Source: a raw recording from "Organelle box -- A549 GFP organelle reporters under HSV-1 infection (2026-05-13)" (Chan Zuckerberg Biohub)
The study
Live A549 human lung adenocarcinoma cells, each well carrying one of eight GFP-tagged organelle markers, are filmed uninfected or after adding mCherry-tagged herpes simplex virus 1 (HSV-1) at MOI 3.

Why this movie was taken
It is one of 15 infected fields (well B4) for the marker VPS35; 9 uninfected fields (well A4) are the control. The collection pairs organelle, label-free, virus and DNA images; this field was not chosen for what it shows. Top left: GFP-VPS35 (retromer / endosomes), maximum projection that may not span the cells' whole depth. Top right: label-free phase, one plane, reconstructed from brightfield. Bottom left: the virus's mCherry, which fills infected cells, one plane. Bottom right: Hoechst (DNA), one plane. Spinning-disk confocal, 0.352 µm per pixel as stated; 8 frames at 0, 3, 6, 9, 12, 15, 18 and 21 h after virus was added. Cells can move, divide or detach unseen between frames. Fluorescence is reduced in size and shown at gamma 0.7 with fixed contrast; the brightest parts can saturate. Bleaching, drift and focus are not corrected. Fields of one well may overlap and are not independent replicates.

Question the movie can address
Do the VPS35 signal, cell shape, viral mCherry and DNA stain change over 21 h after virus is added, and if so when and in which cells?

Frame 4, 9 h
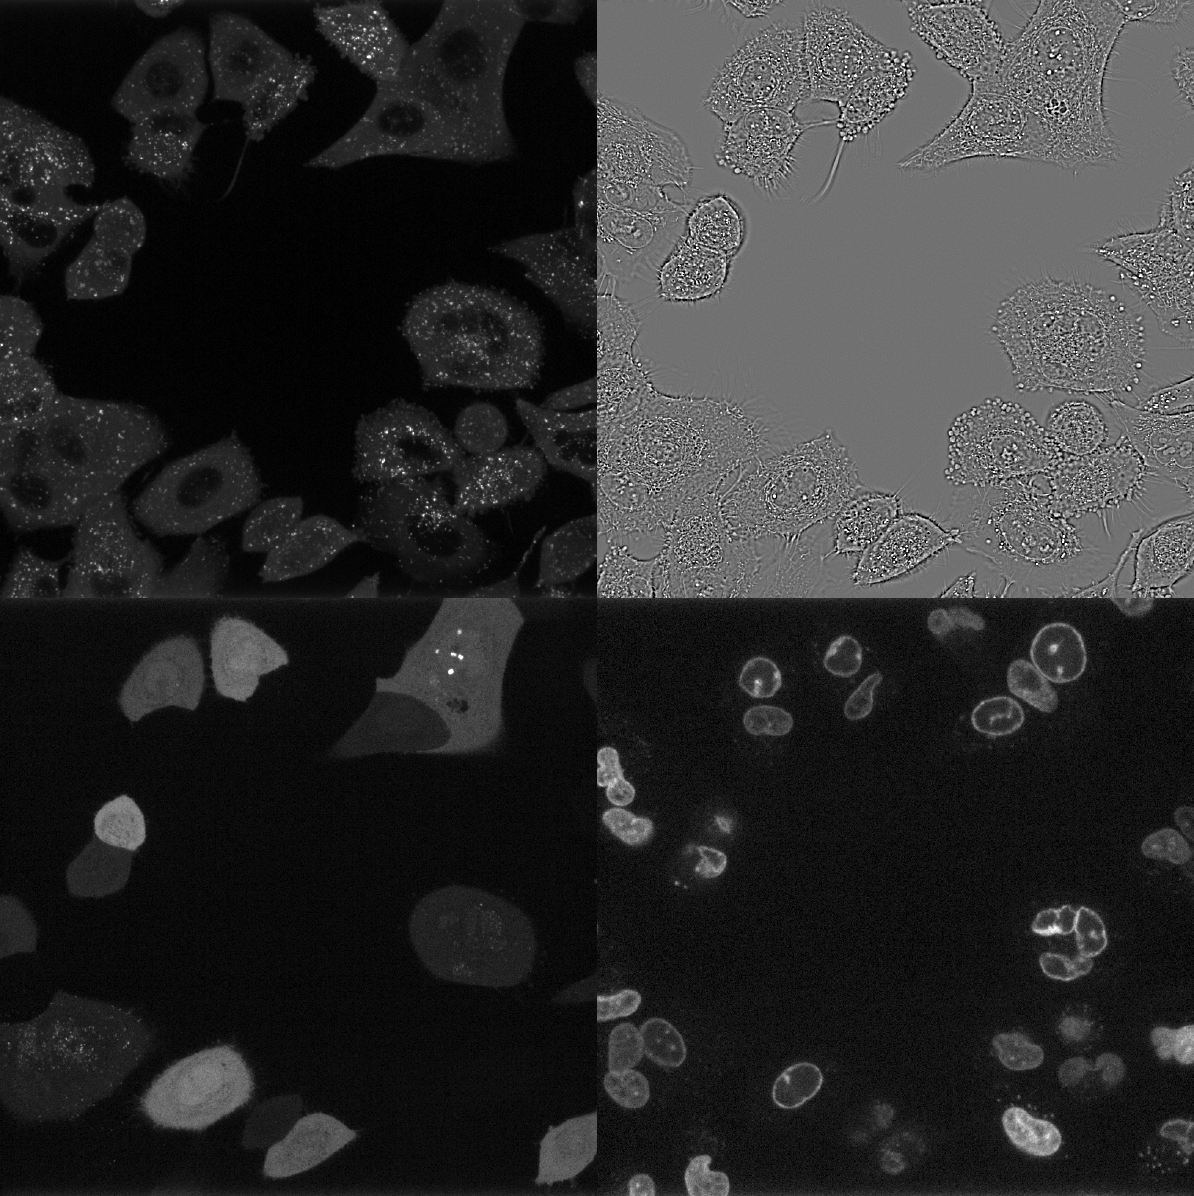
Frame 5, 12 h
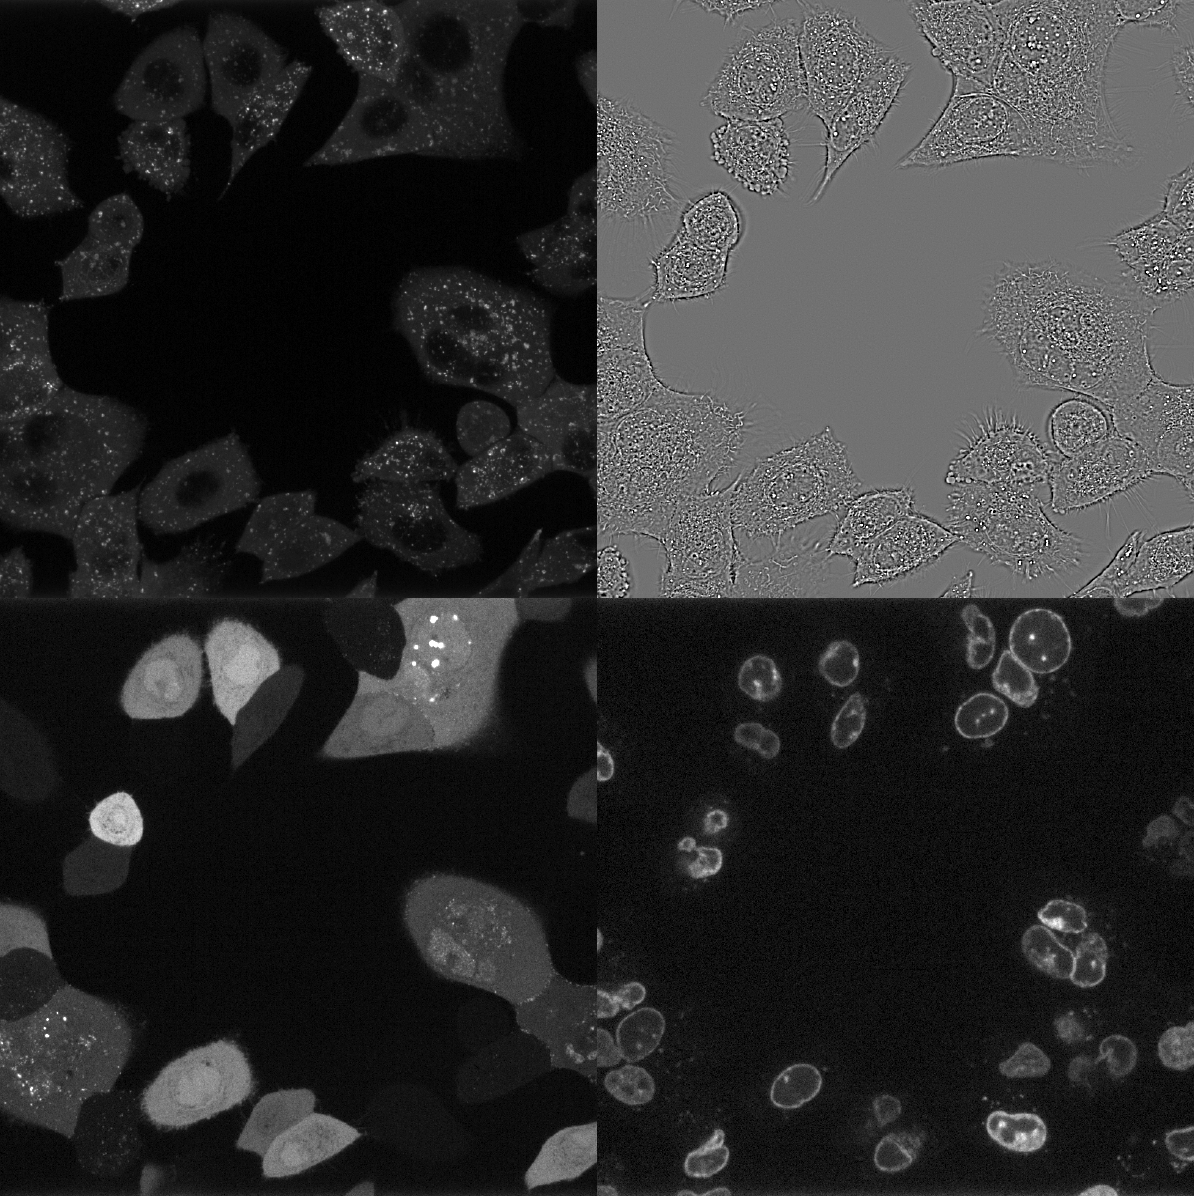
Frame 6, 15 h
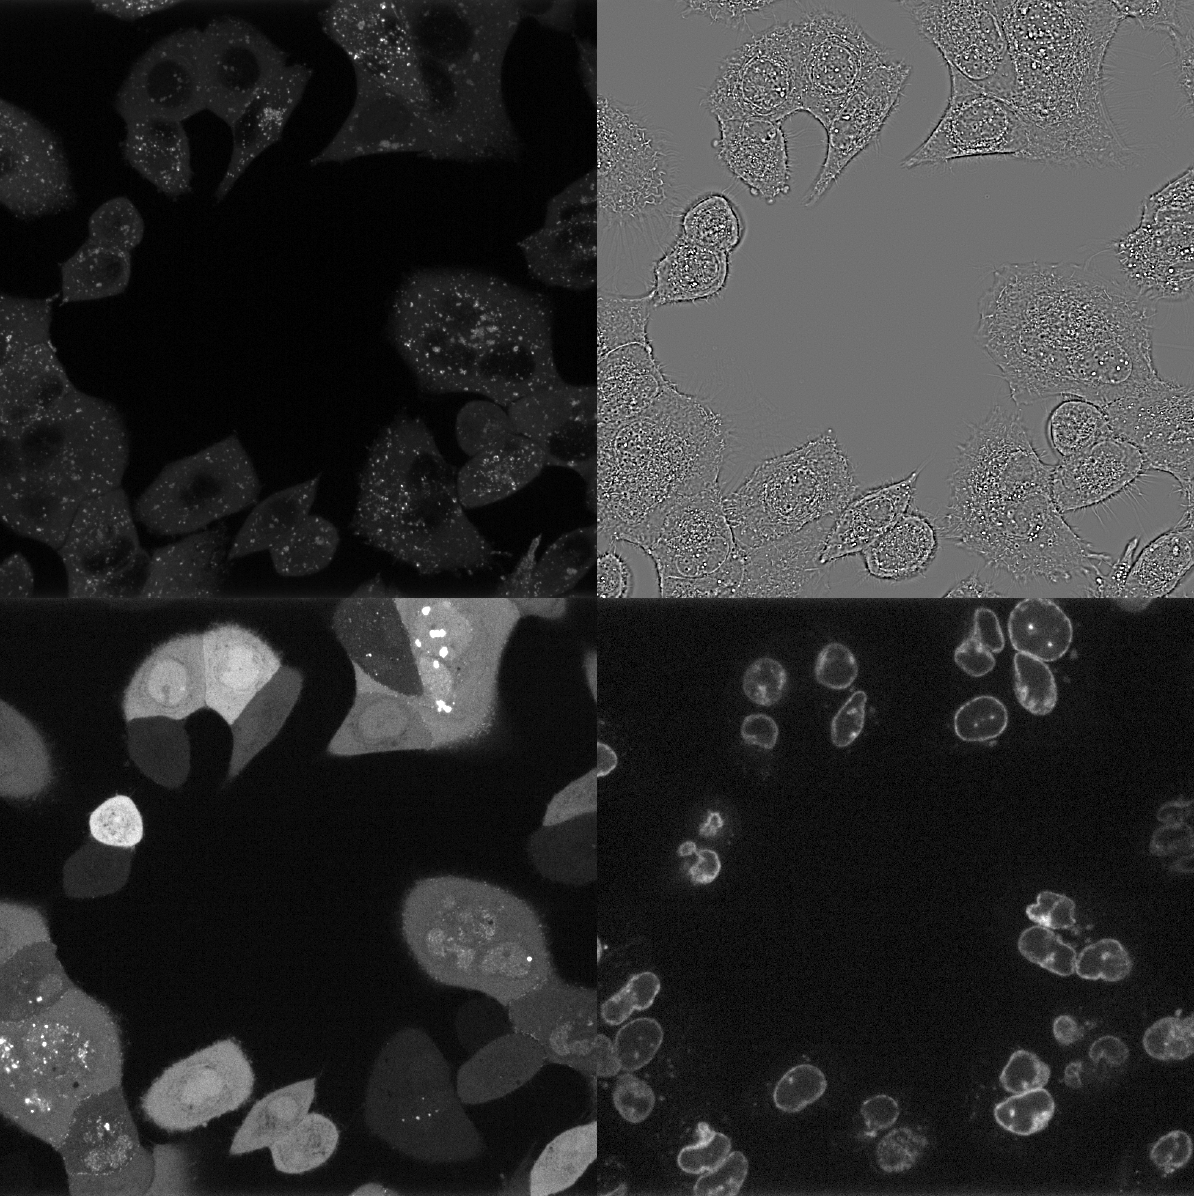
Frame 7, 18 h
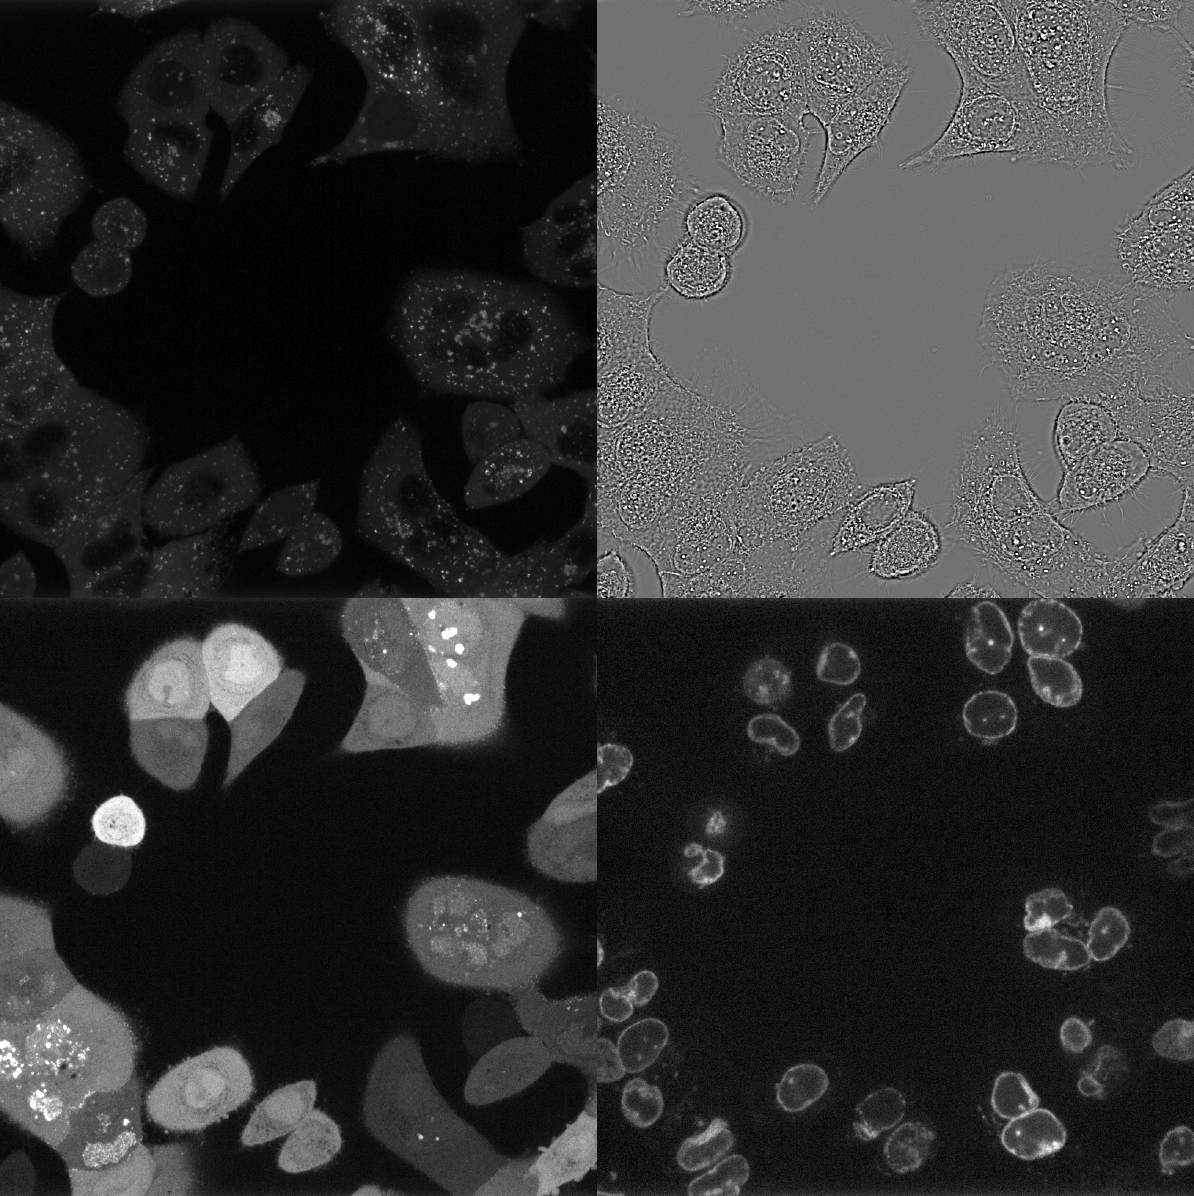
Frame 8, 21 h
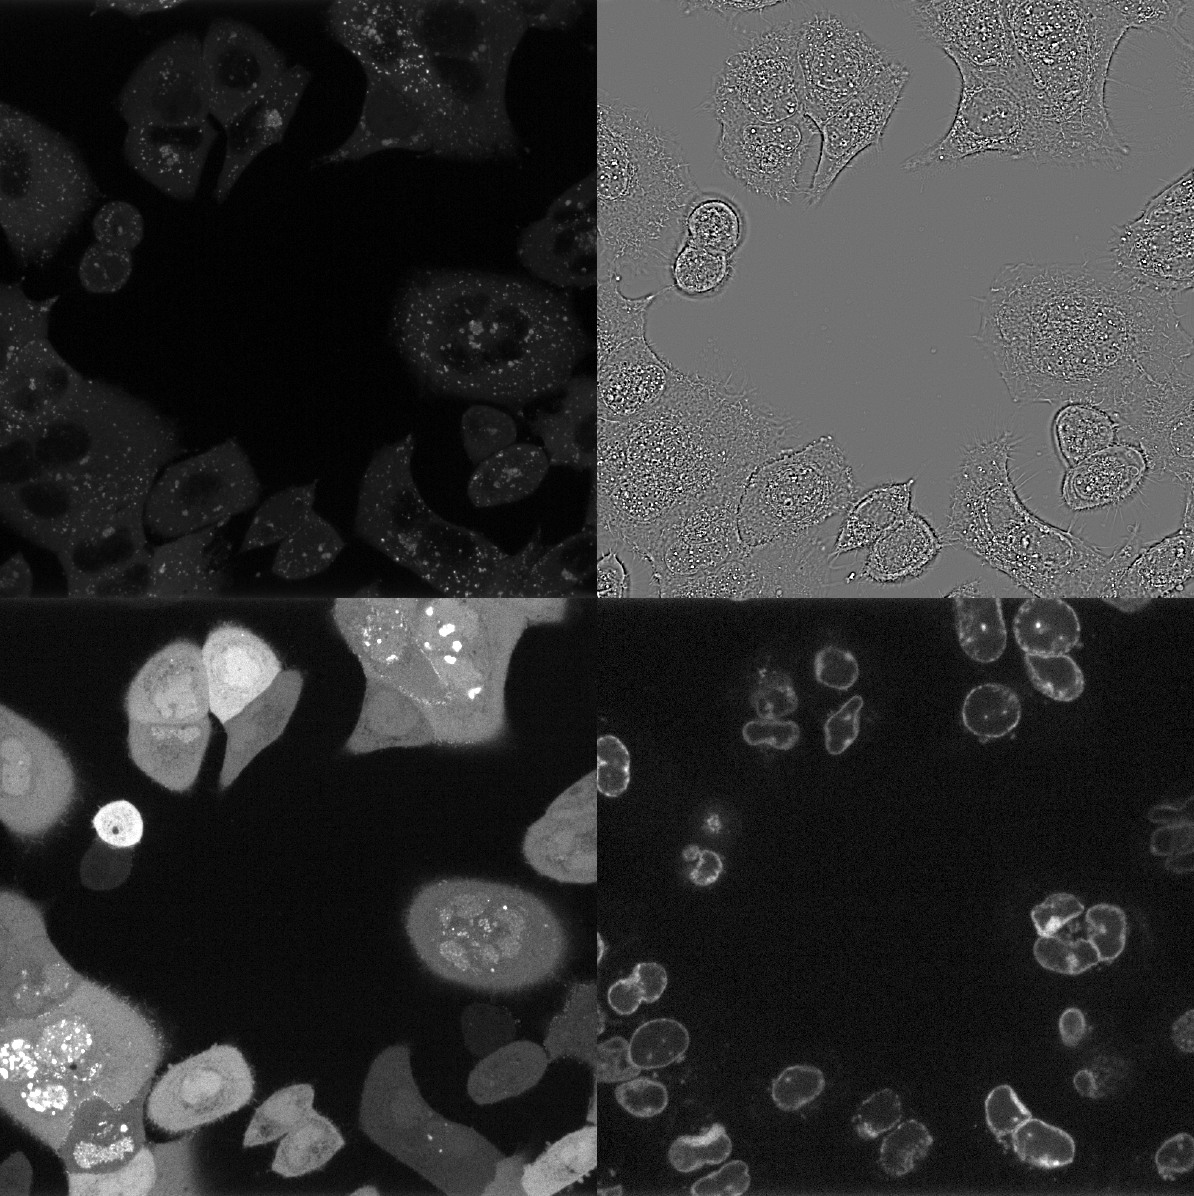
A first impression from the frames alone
MCherry foci form in dim cells and stay absent from much brighter ones. Seen: the large lower-left cell and the multinucleate cell already carry discrete mCherry points at 9 h, while their diffuse signal is low. The punctate top-edge cell shows specks at 12-15 h when it is one of the dimmest expressers. The oval cell and the top-left pair are brighter and earlier, yet keep mostly smooth signal to 21 h. Inference: total reporter concentration or time since onset does not by itself set focus formation. A cell-specific factor may decide it, such as viral genome number, stage, fusion state, or a second viral protein acting as scaffold. If the mCherry is fused to a capsid or tegument protein, foci could mark assembly sites; if it is free mCherry, foci would be hard to explain without aggregation or uptake into a compartment.

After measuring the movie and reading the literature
Virus spots show no simple brightness threshold
In cells infected with a red-tagged herpesvirus, about one imaged cell region in five (22 of 113 at 21 h) has bright red spots, mostly in the nucleus, and no single level of overall red glow separates regions with spots from those without.

Three tests this finding needs were not made: tracking each cell's spot onset against its reporter onset across fields, looking in other focal planes, and naming the tagged protein.

Herpes simplex virus builds capsids in the nucleus. Here its mCherry appears as a smooth glow filling infected cells and as bright spots. The first reader saw spots in dim cells and not in brighter, earlier ones.

In the main movie this holds in part. At 9 h the large lower-left cell (diffuse level 54) has 32 spots and a smooth cell of equal brightness (59) has none, while planted weak spots were recovered in 11 and 12 of 12 trials. That is one matched pair. The oval cell, at 161 by 6 h and 451 by 21 h, never showed more than three spots, although strong planted ones were found in at least 10 of 12. But weak spots would be hidden there; the right cell of the top pair had six weak spots at 9 h and cannot be tested from 15 h; and the cell with the largest spots is itself bright. 'Absent' and 'dim' are both too strong.

Across four infected fields of one well, 15 of 66 regions at 12 h and 22 of 113 at 21 h hold at least three strong spots. Spot count does not correlate with diffuse level (rho -0.25 to 0.08). However, the dimmest third has fewest positives from 15 h (3 of 38 at 21 h, against 19 of 75), detection is worse in bright regions, and total reporter shows a weak trend at 15 h (rho 0.27, p 0.065). So no simple threshold is seen, but a weak positive link is not excluded. One uninfected field has none. Spots favour nuclei: 24 of 26 at 9 h, 281 of 418 at 21 h, against 41-46% of area.

Time since onset is untested beyond named cells, and in another field one faint cell was already spotted at 6 h.

What the spots are is inferred. Nuclear origin, growth and specks at cell borders fit a capsid-associated product such as tagged VP26, known to give capsids and aggregates in part of a culture. A uniform early glow does not fit a VP26 fusion alone, so a separate or cleaved mCherry, or a mixed stock, must be considered. Stage is less favoured because nuclear DNA pattern does not differ, on few nuclei. Nuclei were larger in spotted regions at 12-15 h, so size or stage stays open. Some cytoplasmic spots overlap VPS35.

mCherry is a single plane, so projection did not make the spots. What is left beyond PMC3432071 is only a live comparison of spots with glow, whose cause probably depends on the construct.

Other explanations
Percentages overlap.
(a) Mixed or altered virus stock, some genomes giving a capsid-associated fusion and others essentially free mCherry (about 20%). For: two phenotypes at matched brightness; unstable VP26-fusion stocks are reported, though those lost fluorescence. Neighbour test: adjacent positive pairs 2 v 1.24 expected (12 h, p 0.36), 5 v 3.86 (15 h, p 0.33), 8 v 2.82 (21 h, p 0.0045; inflated by splitting of a foci-rich cell). Needs sequencing or plaque cloning.
(b) Progression stage, smooth cells stalled before assembly (about 15%). Against: Hoechst is at the nuclear rim in the oval cell by 9 h, and rim/centre ratio does not differ (1.34 v 1.21, 1.46 v 1.31, 1.36 v 1.28 for negative v positive; 5, 12, 11 positive nuclei; p>0.5). Small numbers, so not excluded.
(c) Cell size, flatness or fusion. For: positive nuclei larger (2381 v 1611 px, p 0.034; 2091 v 1257, p 0.003; 2266 v 1720, p 0.069) and positive regions larger (p 0.076, 0.014, 0.0016). Against: region area did not differ at 12 and 15 h after dropping edge and irregular regions (p 0.82, 0.62; 4 and 8 positives); not rerun at 21 h. Open.
(d) Optical: foci out of the plane or hidden by haze. Real for weak foci. Haze cannot explain the pair at D 54-59; foci in other planes could.
(e) GFP bleed-through. GFP at nuclear foci v shifted points: 4.4 v 5.0, 8.3 v 6.4, 8.6 v 7.1, so unlikely. Cytoplasmic spots 19.9 v 5.7, 18.2 v 17.2, 17.5 v 7.6: endosomal overlap or bleed-through remains open there.

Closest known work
Nearest: PMC3432071 (opened), HSV-1 with tagged VP26. Same: nuclear capsid spots and growing nuclear aggregates in a fraction of cells (25% of nuclei at 6 h, 70% at 10 h, GFP fusion). Different: Vero cells fixed at set times, known fusion, no comparison with diffuse signal in the passages read. Left as new: only the live per-region comparison of foci with diffuse signal, in one well with an unnamed tag.
PMC12153267 (opened): Venus-Us11 HSV-1; progeny and nucleocapsid maturation start only above a late-protein threshold. No threshold seen here, but this reporter's kinetic class is unknown, so it is not contradicted.
PMC5977239 (opened): HSV-2 VP26-mNeonGreen; reviews aggregates and instability of earlier fusions.
PMC6570482 (opened): ICP4-YFP diffuse, focal and cytoplasmic phenotypes; foci follow rising ICP4.
PMC7948757 (opened): ICP0/gC timestamp reporter; stages vary between cells.
PMC3116869 (opened): pseudorabies viruses with a cell-filling reporter and a punctate nuclear VP26-mRFP.
PMC2913958 (not opened, abstract): mutant-VP26 HSV-1 with aggregated nuclear capsids.

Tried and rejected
- Nuclear GFP bleed-through: unlikely.
- Camera spots or autofluorescence: none in one uninfected field.
- Single diffuse threshold: not supported. At 12 h 16 of 21 whole regions with D>150 had zero foci; at 15 h 17 of 27. In the same whole-region set, negatives brighter than the brightest positive: 13 of 22 at 9 h (only 1 positive), 6 of 31 at 12 h, 6 of 38 at 15 h.
- Total reporter: rho -0.18, 0.06, 0.27 at 9, 12, 15 h (p 0.42, 0.75, 0.065), so a weak positive link is not excluded.
- 'Time since onset does not matter' as a general claim: withdrawn. In one other field a faint cell was already punctate at 6 h, so foci can also come with early onset.
- Clustering and larger region area: not trusted, because regions merge or split.
- Raw-data handling: mCherry is a single plane, so projection cannot create the foci; size reduction and gamma may blur or merge small foci, and saturation caps large ones, but neither would make one of two equally bright cells spotted.
- Checks failed and gave no data. Named cells were placed by hand.

